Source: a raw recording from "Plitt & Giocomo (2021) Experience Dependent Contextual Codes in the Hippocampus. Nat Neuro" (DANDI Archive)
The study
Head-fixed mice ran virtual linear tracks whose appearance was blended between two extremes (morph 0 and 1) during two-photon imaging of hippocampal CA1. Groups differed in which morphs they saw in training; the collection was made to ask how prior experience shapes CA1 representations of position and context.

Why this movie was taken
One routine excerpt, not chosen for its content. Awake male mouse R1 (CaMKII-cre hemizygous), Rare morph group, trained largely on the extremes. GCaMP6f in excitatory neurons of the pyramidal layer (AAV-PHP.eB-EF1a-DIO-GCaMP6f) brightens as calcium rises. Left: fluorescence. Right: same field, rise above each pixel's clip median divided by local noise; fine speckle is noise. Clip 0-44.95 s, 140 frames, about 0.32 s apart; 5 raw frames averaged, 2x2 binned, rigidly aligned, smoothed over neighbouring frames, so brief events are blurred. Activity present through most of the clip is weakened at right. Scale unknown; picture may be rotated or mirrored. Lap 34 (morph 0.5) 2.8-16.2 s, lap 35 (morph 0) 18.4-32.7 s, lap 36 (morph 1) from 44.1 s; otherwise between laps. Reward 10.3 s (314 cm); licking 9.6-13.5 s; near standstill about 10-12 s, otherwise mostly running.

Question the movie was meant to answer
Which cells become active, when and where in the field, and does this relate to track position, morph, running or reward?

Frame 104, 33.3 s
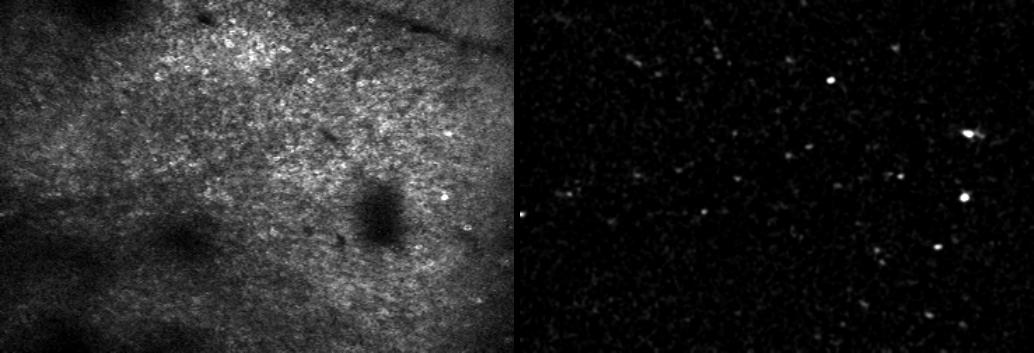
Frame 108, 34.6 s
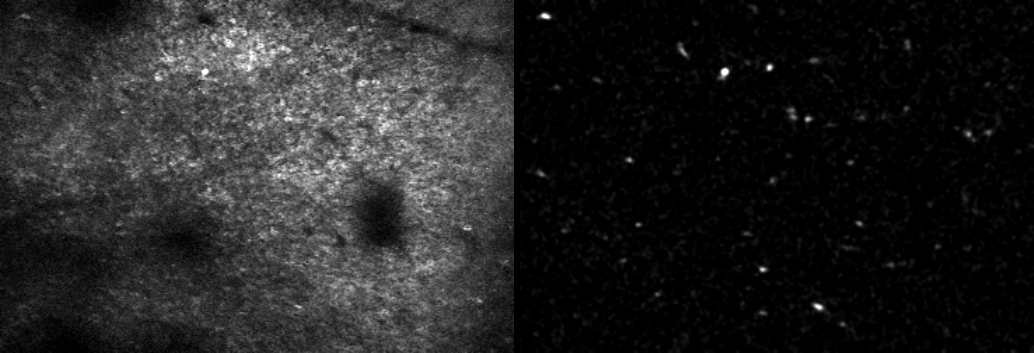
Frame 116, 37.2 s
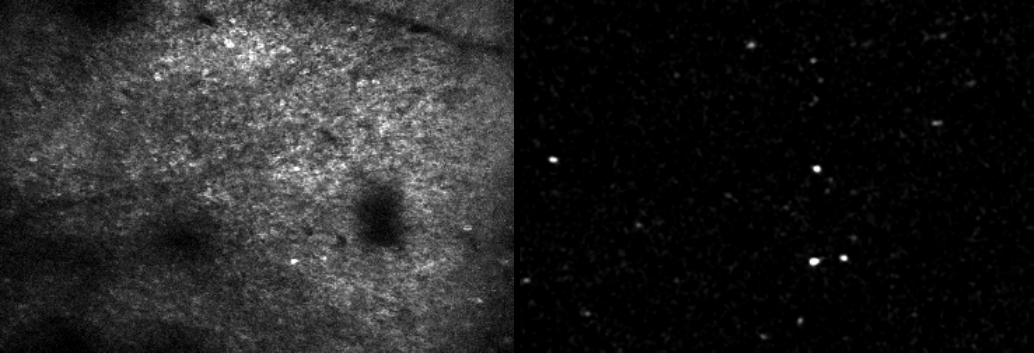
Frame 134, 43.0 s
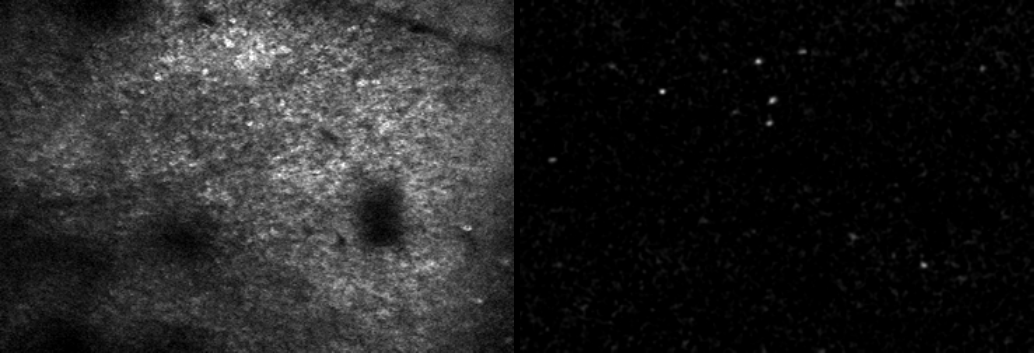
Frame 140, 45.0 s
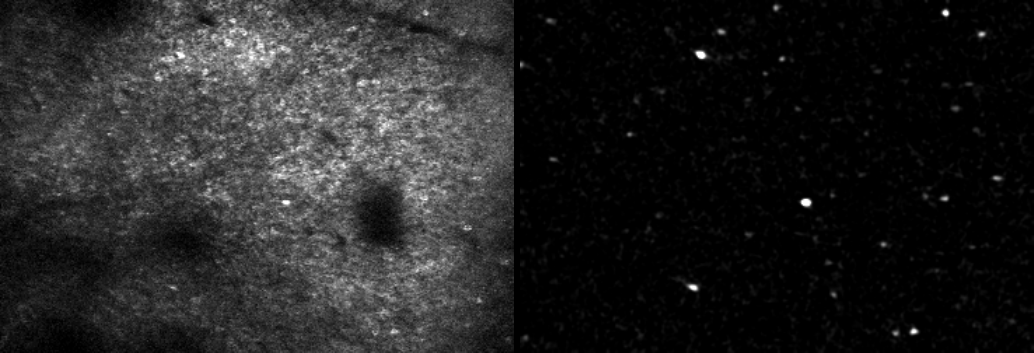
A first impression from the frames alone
The ensemble that opened the morph 0.5 lap re-fires as morph 1 begins, after being skipped at the start of morph 0. Seen in frames: sites bright at 45.0 s fall on those bright at 3.2-4.9 s (the very strong cell beside the dark patch, the side cell, two near the upper edge, a pair low in the field). The notes count 11 of 14 repeating from lap 34's start against 2 from lap 35's. Early and later members keep their order. Established: CA1 can remap discretely between familiar contexts. Inference: after training mostly on extremes, the blended track's start may have been assigned to the morph 1 map. There is one lap per morph and only 0.9 s of morph 1.

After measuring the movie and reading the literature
Blended track starts like one of two tracks
As one mouse set off down a half-and-half virtual track, 12 of the 22 brain cells later seen at the start of one pure track were active, in the same order, but only 2 of those 22 were active at the start of the other pure track; whether the track's look or the long pause beforehand caused this is untested.

CA1 place cells fire at particular places, and two tracks treated as different contexts recruit largely different cells. Here a mouse ran a half-blended track (lap 34), then one extreme (morph 0, lap 35), then began the other (morph 1, lap 36).

The tests that would settle the meaning are missing: more 0.5 laps in the session, the rest of lap 36, and laps matched for the preceding wait. The one substitute, matching cells to the same mouse's other session, failed for every morph.

What is seen is firm. Of 22 sites active as lap 36 begins, 12 were active as lap 34 began and 2 as lap 35 began, against about one by chance; the 12 keep their order (Spearman 0.97). Frame correlation reaches 0.65 against lap 34 and the mean 0.05 against lap 35, and survives removal of the brightest cell. The raw panel shows it too, so background subtraction did not make it, and smoothing over neighbouring frames cannot link events 40 s apart. Excerpting does matter: it leaves one lap per morph and 0.9 s of lap 36. The reader's 11 of 14 is too high.

The likeliest reading, about 55%, is that the start of this blended lap used the map of morph 1. In the same mouse's other session, 0.75 and 1 laps match each other, two morph 0 laps match each other, and unlike laps match less. Across the two Rare mice, 6 near-morph pairs give r 0.27-0.51 and 7 far pairs 0.12-0.28, overlapping slightly.

Several measurements cut the other way. In that other session even unlike laps share 15-46% of starters, so the 35-50% shared by laps 34 and 36 is not clearly map identity. In mouse R3, 0.5 laps keep 38-60% of starters in a morph 0 lap. Frequent mice do not follow the near/far rule. And the interval before lap 34 resembles that before lap 36 (7 of 24 sites) but not that before lap 35 (0 of 24), partly through one bright cell. Lap 36 followed a long wait and lap 35 a short one, so history is confounded with morph; I give it about 25%. Most shared cells are quiet in the intervals, though 4 of 12 rise just before lap 36's recorded start.

Nothing here tests the role of training, or whether the choice is all-or-none. The source paper could not be opened, but its record states this subject. The nearest paper opened, PMC9065029, reports attractor-like CA1 responses to morphs; PMC7282808 gives the inference account. What remains is one clean example of a known kind of remapping.

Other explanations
1. Lap history, about 25% (raised after a new test). Lap 36 follows an 11.4 s wait, lap 35 a 2.2 s one; lap 34 follows at least 2.8 s. The interval before lap 34 resembles that before lap 36: 7 of 24 sites recur there and 0 of 24 in the interval before lap 35; max r 0.40, falling to 0.19 without one bright cell. So laps 34 and 36 may share a similar prelude. F1 lap 91, after 11.2 s, hardly resembles laps 89/90 (0.05, 0.00), though its morph differs too. Against: 0 of 12 shared sites are active in the second interval up to 43.3 s and 1 of 12 before lap 34; R3 499 laps after at least 2.8 s and 2.2 s still share starters.
2. Lap 35 was an unusual lap, about 10%: no second morph 0 lap in the clip. Against: in R1 429 all 4 lap starts match other laps.
3. Graded mixture, about 8%. For: in R3 494 the two 0.5 laps keep 60% and 38% of starters in the morph 0 lap. Against here: 2/31 lap 34 sites in lap 35, within chance range (95th percentile 2).
4. Artefact or chance, about 2%. Duplicate frames: 10 of 22 sites differ. Neighbour smoothing spans one frame, not 40 s. The median subtraction and noise scaling are excluded by the left panel.
5. Speed: means 40-56, 46-54 and 47 cm/s; lap 35 is not an outlier.

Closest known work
Nearest opened: PMC9065029, Nat Commun 2022 (passages): CA1 calcium imaging in shapes morphed between two familiar ones, with sigmoidal, attractor-like population responses and abrupt cell changes. Same kind of result; differs in free foraging, one environment per day.
PMC7282808, Sanders et al. 2020 (passages): inferred-context theory of morph experiments; reviews Wills 2005 (complete remapping) and Leutgeb 2005 (partial), and cites the Plitt & Giocomo preprint as a similar result on variability of training. Theory, no laps on these tracks.
PMC12510668 (passages): cites Plitt & Giocomo, with Leutgeb, for progressive changes between two maps.
PMC8893323, Plitt & Giocomo 2021: not openable; source of the data.
PMC12229899 (passages): related laboratory's task, where distance run in the variable inter-lap zone did not predict firing on the next lap in about 93% of reward-relative cells; indirectly against lap history, but another cell class and task.
PMC4046921: abstract only, gradual CA3 transitions.
Left as new: only this one-lap example; no new principle.

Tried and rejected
Cell matching across the two R1 sessions: fields register (peak 0.77, overlap r 0.82), yet lap-start patterns match for no morph (max r 0.08). R3's two sessions match weakly at the start (max 0.20). The R1 failure could be turnover between sessions (inference); it supports no morph assignment. Whole-lap comparison of laps 34 and 36: impossible, clip ends at about 45 cm. Laps 34 and 35 late in the track: at most r 0.18. My first draft said that the shared cells are silent in both intervals; a check corrects this (4 of 12 above threshold in the last frames before lap 36, 1 of 12 before lap 34). Direct paper lookups and ten searches did not give the source text.

